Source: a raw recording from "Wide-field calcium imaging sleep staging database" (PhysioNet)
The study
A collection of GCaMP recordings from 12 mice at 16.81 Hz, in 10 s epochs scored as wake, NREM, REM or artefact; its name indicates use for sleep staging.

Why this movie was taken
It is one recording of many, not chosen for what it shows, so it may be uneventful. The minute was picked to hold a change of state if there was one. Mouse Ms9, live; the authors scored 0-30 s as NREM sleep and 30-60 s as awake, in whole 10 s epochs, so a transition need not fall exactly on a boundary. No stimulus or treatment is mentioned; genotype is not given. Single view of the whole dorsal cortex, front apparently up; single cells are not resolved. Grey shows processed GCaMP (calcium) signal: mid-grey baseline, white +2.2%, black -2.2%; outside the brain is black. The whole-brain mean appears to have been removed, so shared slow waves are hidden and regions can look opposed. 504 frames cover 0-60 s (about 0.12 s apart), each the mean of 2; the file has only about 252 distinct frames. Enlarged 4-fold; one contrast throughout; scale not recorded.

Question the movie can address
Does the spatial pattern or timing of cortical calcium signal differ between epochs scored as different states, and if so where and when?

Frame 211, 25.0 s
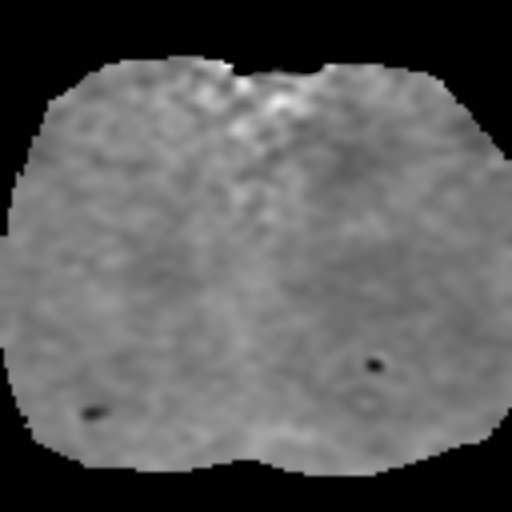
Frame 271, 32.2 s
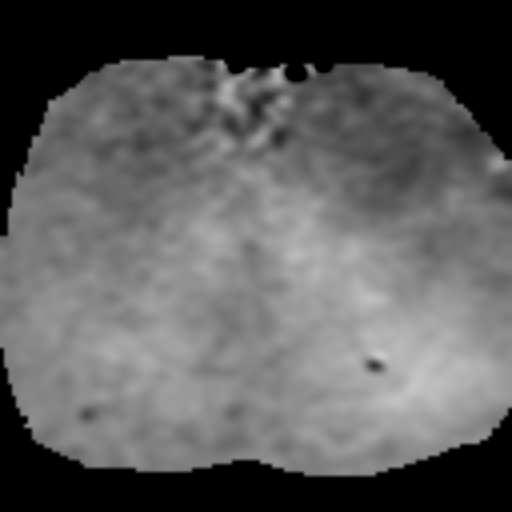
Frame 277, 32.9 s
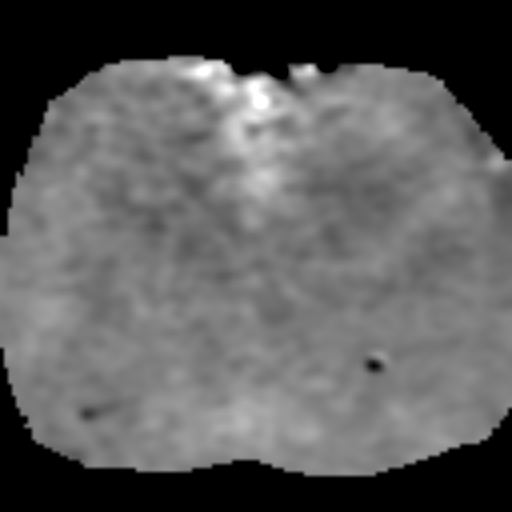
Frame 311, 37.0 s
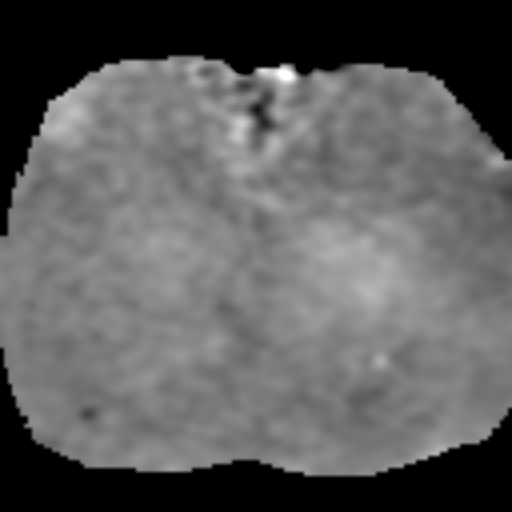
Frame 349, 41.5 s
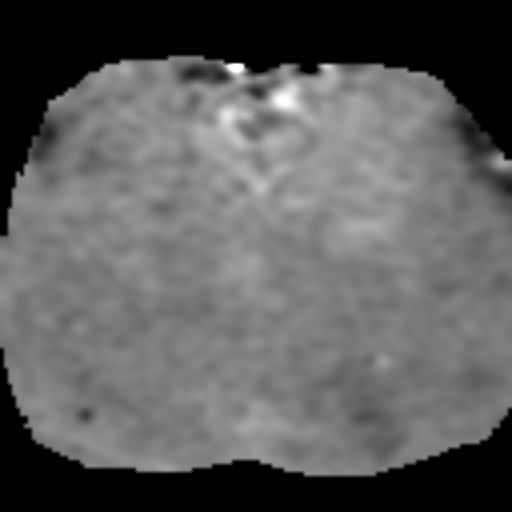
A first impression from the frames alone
The strongest front-to-back reversal comes two seconds after the scored waking boundary and is followed by a retreating low zone and a medial frontal rise of about three seconds. At 32.2 s frontal cortex is 0.6-0.7% below the mean on both sides while parietal and right posterolateral cortex is high. The low zone then appears to move backward and laterally to about 35 s, and medial frontal signal stays near 1.1% from 32.7 to 36 s. The ordered cluster could be the real arousal: one last large slow wave, then medial frontal recruitment or falling blood volume over the sinus. It is unlike the other passages in size, depth and the abruptness of its posterior part. That abruptness and the marginal bright-dark pair leave movement as a serious rival.

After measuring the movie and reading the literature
Brief front-low cortical pattern, not specific to waking
Two seconds into the first epoch scored awake, the front of one mouse's cortex briefly became dimmer than the back, but three similar events in the same mouse fell in epochs scored as NREM sleep, so this looks more like an ordinary sleep-type event than a signature of waking; what causes it was not tested.

What could not be tested comes first. There is no EEG, EMG, reflectance trace or unsubtracted signal, so neither the arousal nor the vascular cause can be settled. Two tests also went against my own first reading of the second phase.

Something stands out at 32.1 s. For two displayed frames the frontal cortex on both sides falls about 0.6% below the mean while parietal and right posterolateral cortex is 0.5-0.9% above it. The front-minus-back index reaches -1.12, against a robust SD of 0.26 and a next unrelated low of -0.62. Fine image structure does not change, while the same measure catches movement at 1.1 and 46 s. Averaging two raw frames limits timing to about 0.12 s. Removing the brain mean could have created the sign of either half, since a posterior rise alone would push the front down; it would not make only these frames stand out.

The rest of the description needs correction. The low zone does not sweep backward: it fades, and a second bilateral low appears near somatosensory cortex at 32.8-34.0 s. The midline frontal rise peaks at 33.1-34.3 s and declines, and the posterior midline rises with it. A dark spot vanishes at 34.2 s, a real step that makes the tail unsafe.

The claim that this is the real arousal is not supported. Three of three matching events in the same mouse's two other movies lie in NREM-scored epochs. On a generic index, all 37 deep front-low frames in the five other movies are NREM-scored. Over seven NREM-to-wake boundaries in four mice, such lows are no deeper than at random times (p 0.14, or 0.36 without this movie). Against this, two of the seven boundaries, in Ms5 and Ms3, have deep lows 2.4 and 0.7 s before them, and unscored brief arousals remain possible.

The two-step order appears in three of four events, with a lag near 1 s in three of three Ms9 movies. But random templates match that lagged correlation in 7% and 11% of cases, and the second pattern is not slower than the first. Blood volume therefore remains only a possibility, suggested by the midline shape and the delay.

The nearest paper opened is PMC9653484, which already describes front-back organisation of mouse cortical calcium in sleep after global-signal removal. What is left is a descriptive sequence in one mouse. The dataset's paper was not found.

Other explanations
1. Arousal-linked slow event, about 20%. For: 2 s after the boundary; deep lows just before 2 of 7 boundaries (Ms5 -3.9, Ms3 -3.2); human awakenings show low-frequency rises first (PMC12459234). Against: 3 of 3 matching Ms9 events lie in NREM-scored epochs; both other Ms9 boundaries lack it; no enrichment over 7 boundaries. Unscored microarousals could rescue it; EMG is needed.
2. Movement or another non-neural artefact at 32.1 s, about 10%. For: 0.24 s and abrupt. Against: no fine-structure change, with working positive controls. A smooth illumination or strain change is not excluded.
3. Mean removal making opposition out of one-sided change. Very possible for the sign in either region: a posterior rise alone would push the front down, and a cortex-wide fall would brighten weakly responding midline tissue. Not testable here; it does not explain why those frames stand out.
4. Second phase: blood volume over cortex and midline veins, backward neural spread, or medial frontal recruitment. The midline shape and roughly 1 s delay suit blood; the random-template and spectral tests do not support it. The low jumps rather than sweeps, which weakens spread. Undecided. Movement at 34.2 s affects the tail.

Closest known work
NEAREST, opened: PMC9653484 (passages), mouse cortex-wide calcium imaging in sleep with global-signal removal by regression; cortical activity in sleep organised mainly along the anterior-posterior axis. Same: front-back opposition after global removal. Differs: no single-event sequence in the passages read. Left as new: only the descriptive 2-step order in 3 of 4 events of one mouse, which failed a specificity test at the usual 5% level.
PMC5401891 (opened, passages): voltage imaging, mice, anaesthesia toward waking; recurring slow-wave motifs. Differs: anaesthesia, voltage.
PMC7189682 (opened, passages): GCaMP6f slow waves under ketamine, mostly starting prefrontally. Differs: anaesthesia, one hemisphere.
PMC7758068 (opened, passages) and PMC9941497 (opened, passages): vessels oscillate in NREM; constrict on waking from REM, and in the latter also in NREM microarousals. Same: possible vascular cause. Differs: no calcium map.
PMC12459234 (opened, passages): human EEG awakenings, low-frequency power first. Differs: species and method.
PMC13183868 (not opened; abstract opening): microarousal firing in mouse motor cortex.

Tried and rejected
Waking specificity: 7 boundaries in 4 mice, no enrichment of frontal lows. My first draft miscounted these as three boundaries in two other mice; there are 4 in 3 other mice plus 3 in Ms9.
Vascular second phase: predicted a slower signal; not found.
Specific 1 s order: beats circular shifts in 3 of 3 movies, also with the big events removed, but not random templates at 5% (7% and 11%). Among the 4 largest peaks in each movie, 7 of 12 (6 of 11 without the template event) had a second-pattern change above the 90th percentile, and 5 of 12 a midline rise (none in fc3). The main-movie test is circular, since the template came from it.
Raw frontal-to-somatosensory correlation: zero lag.
Movement at 32.1 s: not supported; step at 34.2 s found.
Backward travel: a jump, not a sweep.
Repeated frames: no exact repeats among the first frames, others not examined.
Not run: event maps in other mice (not registered); all-wake and REM-to-wake movies of other mice were not opened.

